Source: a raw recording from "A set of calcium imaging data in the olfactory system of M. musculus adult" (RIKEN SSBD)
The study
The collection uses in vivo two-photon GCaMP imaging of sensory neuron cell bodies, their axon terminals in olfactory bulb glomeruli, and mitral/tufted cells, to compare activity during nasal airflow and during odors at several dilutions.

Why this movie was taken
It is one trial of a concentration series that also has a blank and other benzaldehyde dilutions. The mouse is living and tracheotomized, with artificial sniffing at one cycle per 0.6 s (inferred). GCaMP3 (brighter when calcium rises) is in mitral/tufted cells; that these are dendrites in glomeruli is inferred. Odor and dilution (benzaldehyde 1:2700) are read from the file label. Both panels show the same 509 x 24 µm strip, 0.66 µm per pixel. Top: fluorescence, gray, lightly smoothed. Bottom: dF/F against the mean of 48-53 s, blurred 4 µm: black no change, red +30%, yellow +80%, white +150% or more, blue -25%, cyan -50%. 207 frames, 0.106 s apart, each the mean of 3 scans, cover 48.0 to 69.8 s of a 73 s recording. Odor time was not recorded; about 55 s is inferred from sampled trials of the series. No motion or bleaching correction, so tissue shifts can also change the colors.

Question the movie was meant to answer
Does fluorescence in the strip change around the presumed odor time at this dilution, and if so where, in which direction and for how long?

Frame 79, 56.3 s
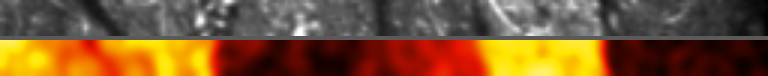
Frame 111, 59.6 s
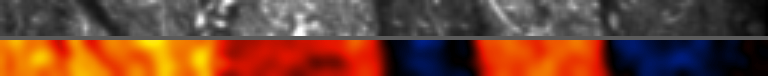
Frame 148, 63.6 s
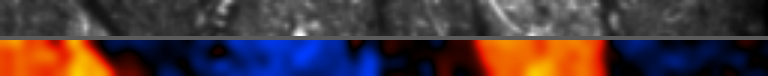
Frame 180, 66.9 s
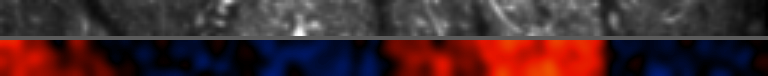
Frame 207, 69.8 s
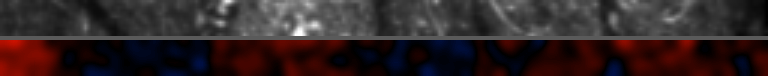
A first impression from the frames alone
The sustained odor elevation falls roughly tenfold while sniff bursts riding on it keep nearly constant size. The notes' trough-to-peak ranges are about 58-82% near 56.3 s, 42-65% near 59.6 s, 27-53% near 63.6 s, 15-40% near 66.9 s and 4-30% at the end. The trough drops from about 58% to 4%, but each burst stays about 23-26%, close to the roughly 20% swing before odor. If the raised floor came only from summed decay of successive bursts (the explanation in note 6), floor and burst should scale together at a fixed sniff period. They do not. This suggests two additive components: airflow-locked bursts of nearly fixed size, plus a slow odor-dependent drive. The slow drive could be tonic sensory input, spillover or dendritic glutamate sustaining depolarization, or slow calcium extrusion. GCaMP3 nonlinearity or out-of-focus signal could also flatten burst size.

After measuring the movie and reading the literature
Odor glow fades while sniff pulses stay constant
In one smell-processing unit in one recording from a mouse, the slow glow left by an odor faded over about 13 seconds while the pulse at each artificial sniff kept nearly the same size, but most other units did not behave this way.

What failed or could not be tested comes first. The pattern is not general: of 18 glomerulus-trials with an elevated level after odor, pulse size scales with level in 9, shows no significant slope in 8 (some with few windows or tiny pulses) and is negative in 1. The same glomerulus does not repeat it in any of four other trials. No test of cause was possible: no pharmacology, airflow stop, sensory-terminal imaging or measured indicator curve.

What is seen: in the benzaldehyde 1:2700 trial, dendrites in one glomerulus pulse once per artificial sniff. The level jumps near 55.3 s and sinks until the end. The reader's numbers are right. The mean falls from 0.69 to 0.23 dF/F while the pulse stays at 0.20-0.27, about 1.16 times its pre-odor size. It even grows slightly as the level falls; after odor end the slope is flat. 'Tenfold' depends on the zero: from the level of this glomerulus when silenced, the fall is about twofold. Motion, saturation and frame averaging are unlikely causes.

The central inference holds for this trial. Pulses proportional to the level, as a single fixed decay predicts, fit worse than fixed pulses on a falling floor, even with the lowest possible zero (BIC -900 against -954). Autocorrelated residuals shrink that gap but should not reverse it (inference). My explicit decay simulations also lost, but their rigid pulse shape makes them weak evidence.

Fixed-size independent airflow bursts are not supported. At 1:8100 the same glomerulus starts near silence, rises higher, and its pulses grow nearly fivefold as the level sinks. At 1:300 and 1:100 it drops to a floor with almost no pulses. At 1:2700 pulses come about 65 ms earlier during odor and 33 ms earlier afterwards, although the 1:8100 trial does not repeat this advance.

Across trials pulse size is near zero at the bottom, flat in the middle and small at the top. I infer a slow odor-evoked excitation that sets an operating level, with sniff input passing through threshold and compression. The curve comes from the trials it explains. Indicator saturation can account for the compression at 1:8100, and an extreme setting partly restores scaling at 1:2700.

The nearest paper opened, PMC8059884, already describes sniff-linked plus tonic glutamate signals, slow return after odor and weaker sniff coherence at higher concentration. Only the pulse-against-level relation in one glomerulus remains new. The probable source paper, Iwata 2017 (inferred), could not be read. The finding is real, narrow and of a known kind.

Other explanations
1. Summed decay of successive bursts. Against: proportional-pulse fits are worse by 54-138 BIC. Explicit one- and two-decay simulations with free gain also fit worse (-739 to -805), but they used one rigid pulse shape with width at the grid edge, so that gap is not a fair test. A slow tail recruited only by odor bursts would itself be the slow term. Single fixed decay: 0.07; odor-specific tail: 0.25.

2. GCaMP3 nonlinearity. Tested with inverse Hill transforms (assumed floor 0.10). Hill 1 with a low ceiling (0.6) goes against my reading: the 1:2700 swing then falls 0.69 to 0.36 as mean falls 1.52 to 0.49. At Hill 2.1 with the same ceiling it falls 0.29 to 0.24; with ceilings of 0.8 or more it is flat or rises. The Bz8100 compression disappears with ceiling 0.6 and at Hill 1 with ceiling 0.8. The true indicator curve is unknown. Main cause here: 0.25; cause of the Bz8100 compression: cannot be told.

3. Neighbor or out-of-focus light. Against: sharp edges; slow and fast parts share pixels (r = 0.92, CV 14%). Light from above or below with the same outline is untested. 0.05.

4. Motion, focus, bleaching. Against: block shifts no more than 0.1 px; neighbors differ in direction. Axial motion untested. 0.02.

5. Residual odor drives floor and pulses. For: timing stays advanced after 61.5 s. Against as sole cause: pulses do not shrink with the floor. As source of the slow term: 0.3.

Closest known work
Nearest opened: PMC8059884 (passages; Moran et al. 2021). Same: glutamate onto mitral/tufted dendrites has inhalation-linked and tonic components, slow return after odor offset, tonic part growing with concentration in some glomeruli, and less sniff coherence at higher concentration. Differs: glutamate, not calcium; the passages read contain no pulse size against floor. What is left as new: that within-trial relation in one glomerulus.

PMC8578712 (passages): phasic and tonic glutamate under drug block; no pulse-floor test.

PMC6597857 (passages): prolonged mitral/tufted excitation outlasting a sniff, proposed to shape tonic excitability across inhalations; slow single inhalations.

PMC7378796 (passages): sniff-locked GCaMP6f signals; no odor floor.

PMC3610170 (passages): predicts mitral/tufted signals from sniff-triggered responses scaled by sniff number; no separate slow term in the passages read.

PMC4672005 (passages): mitral/tufted adaptation; no calcium floor.

Not readable: PMC3761593 (odor afterimage), PMC5830510, Iwata 2017.

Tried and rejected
Measurements against my reading:
- Most glomerulus-trials do not show it: 9 of 18 scale after odor; over 57 s to the end, 12 of 21 scale, 6 show no significant slope, 3 are negative.
- Swing is not perfectly constant: slope significantly negative with 1- and 3-cycle windows and in gray.
- Inverse Hill with Hill 1 and low ceiling gives partial scaling.
- Timing advance fails in Bz8100: reference-corrected change is about 36° later in odor and 55° later afterwards (inference), but its pre-odor pulse is 0.01 gray with ±8-12° error.
- The scaling control I first used (columns 50-72, slope 0.44 ± 0.03) spans odor on and off. Post-odor scaling controls exist only in other trials.
- The two decaying trials differ by about 20% in swing near mean 0.40.

Rejected: fixed-size airflow bursts as a rule; slow and fast parts in different pixels; clock drift as cause of the 1:2700 timing shift, since references move 9-13° and 24-31° against 50° and 47°. Bz8100 color values were discarded because the scale clips at 1.5. A script crashed on an argument error and was rerun.

